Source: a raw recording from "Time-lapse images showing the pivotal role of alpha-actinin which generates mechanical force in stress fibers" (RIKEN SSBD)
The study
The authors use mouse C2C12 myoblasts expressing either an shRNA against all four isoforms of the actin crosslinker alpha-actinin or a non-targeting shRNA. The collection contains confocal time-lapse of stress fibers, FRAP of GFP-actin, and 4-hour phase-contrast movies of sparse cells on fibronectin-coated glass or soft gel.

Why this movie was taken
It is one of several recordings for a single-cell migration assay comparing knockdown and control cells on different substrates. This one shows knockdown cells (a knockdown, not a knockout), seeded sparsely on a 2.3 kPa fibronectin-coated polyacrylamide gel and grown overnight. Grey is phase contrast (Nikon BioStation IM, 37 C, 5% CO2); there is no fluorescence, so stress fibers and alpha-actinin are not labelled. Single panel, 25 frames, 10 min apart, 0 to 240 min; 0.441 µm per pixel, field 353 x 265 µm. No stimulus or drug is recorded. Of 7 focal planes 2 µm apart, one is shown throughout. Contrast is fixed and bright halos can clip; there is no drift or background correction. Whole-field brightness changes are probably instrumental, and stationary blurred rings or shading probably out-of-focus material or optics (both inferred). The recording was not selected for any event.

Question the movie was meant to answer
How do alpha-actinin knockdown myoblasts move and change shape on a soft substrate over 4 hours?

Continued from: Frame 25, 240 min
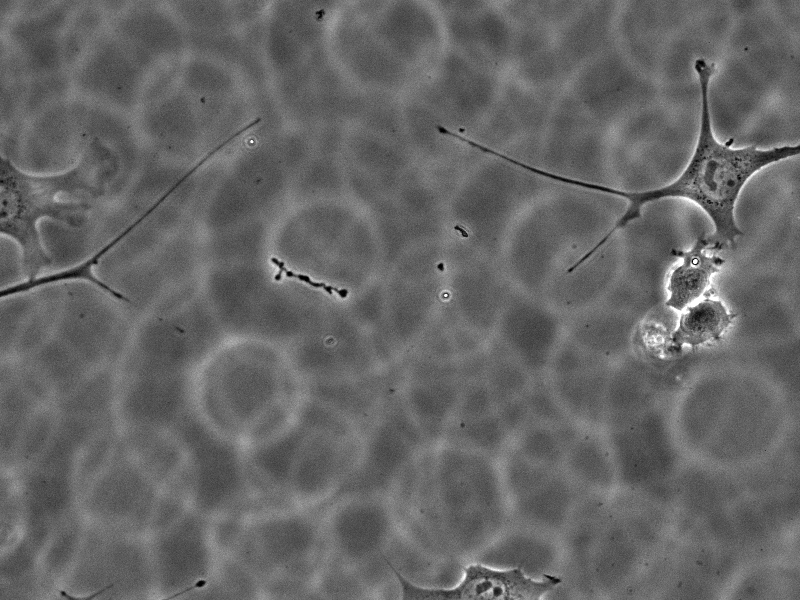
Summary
A myoblast crawls by pushing out actin-driven protrusions, gripping fibronectin and pulling its body forward until rear adhesions fail. Here the cells repeated that cycle in bursts, balanced between a few discrete anchors. Three cells were present at 0 min. The left cell stepped forward at 30–50, 70–90 and 120–130 min, moving about 90 µm before its body left view, while its long tail stayed anchored to 240 min. The polarized cell advanced to 30–40 min, stalled by 70, resumed its heading by 110 and lost a long tail by 130. It then advanced faster and veered, rounded up at 200–210 and was reeled about 110 µm along its last arm by 220. Two similar lobes re-spread by 240, probably daughters. The upper cell moved about 80 µm from its start by 210, then reversed. A newcomer, entering from below by 50–60 min, repolarized repeatedly and was leaving again by 240.

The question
The movie answers partly. On this soft gel the knockdown cells remain motile: nuclei move in spurts of up to about 20 µm in 10–20 min between pauses, and direction is often revised. Shape alternates between broad ruffled lamellae and concave, multi-armed forms with long, thin, persistent tails (0, 50, 130 and 210 min). Advance followed release at 120–130 min (left cell) and 130–150 (polarized cell), but the left cell hardly moved after its 50–60 min recoil, so rear release limits movement without being sufficient. The upper cell's reversal shows at 230–240. The movie cannot show what alpha-actinin depletion changes: it has no control, few cells, exits from view and no labelled actin or adhesions. Long tails and arms also occur in two control recordings on the same gel, where one cell moved about 60 µm net in 4 h; two cells in another knockdown recording moved about 50 and 100 µm. Neither shape nor these few tracks separates the groups. In other work, knockdown C2C12 cells show less of the stiffness-dependent rise in traction, and sparse crosslinking is proposed to make adhesions less stable and migration faster (PMC11347286).

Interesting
1. Thin tails hold for hours: the left and upper cells' long tail tips barely move from 130 to 240 min, although another tail, entering from off-field, slides about 25 µm over the movie. Control tails persist too, so durable grip need not depend on the knockdown. Compare tip lifetimes across many cells, using paxillin imaging and traction force microscopy.

2. A rounded cell travels along its anchored arm before apparent division (210–240 min). A control cell on the same gel also divided on retained, beaded arms, with a furrow visible, so the behaviour is not specific to knockdown and division is likely here. The long recoil spans a single interval. Image histone and membrane labels every minute, and cut the arm by laser.

3. Fine threads survive when a tail seems to part: the left cell's process refills its gap at 80 min, and its remnant is later drawn in and rejoined (120–160 min). Confidence is good for the connection, low for threads guiding regrowth. Label membrane and F-actin, and ablate threads.

4. A gel-bound particle is picked up at 60 min and carried about 30 µm inward by 90, and a granular body rides from a leading arm to above the nucleus. Inward actin flow is the likely carrier. Loss of alpha-actinin speeds actin flow along stress fibers elsewhere (PMC11347286); tracking surface beads in knockdown and control cells would test whether that holds here.

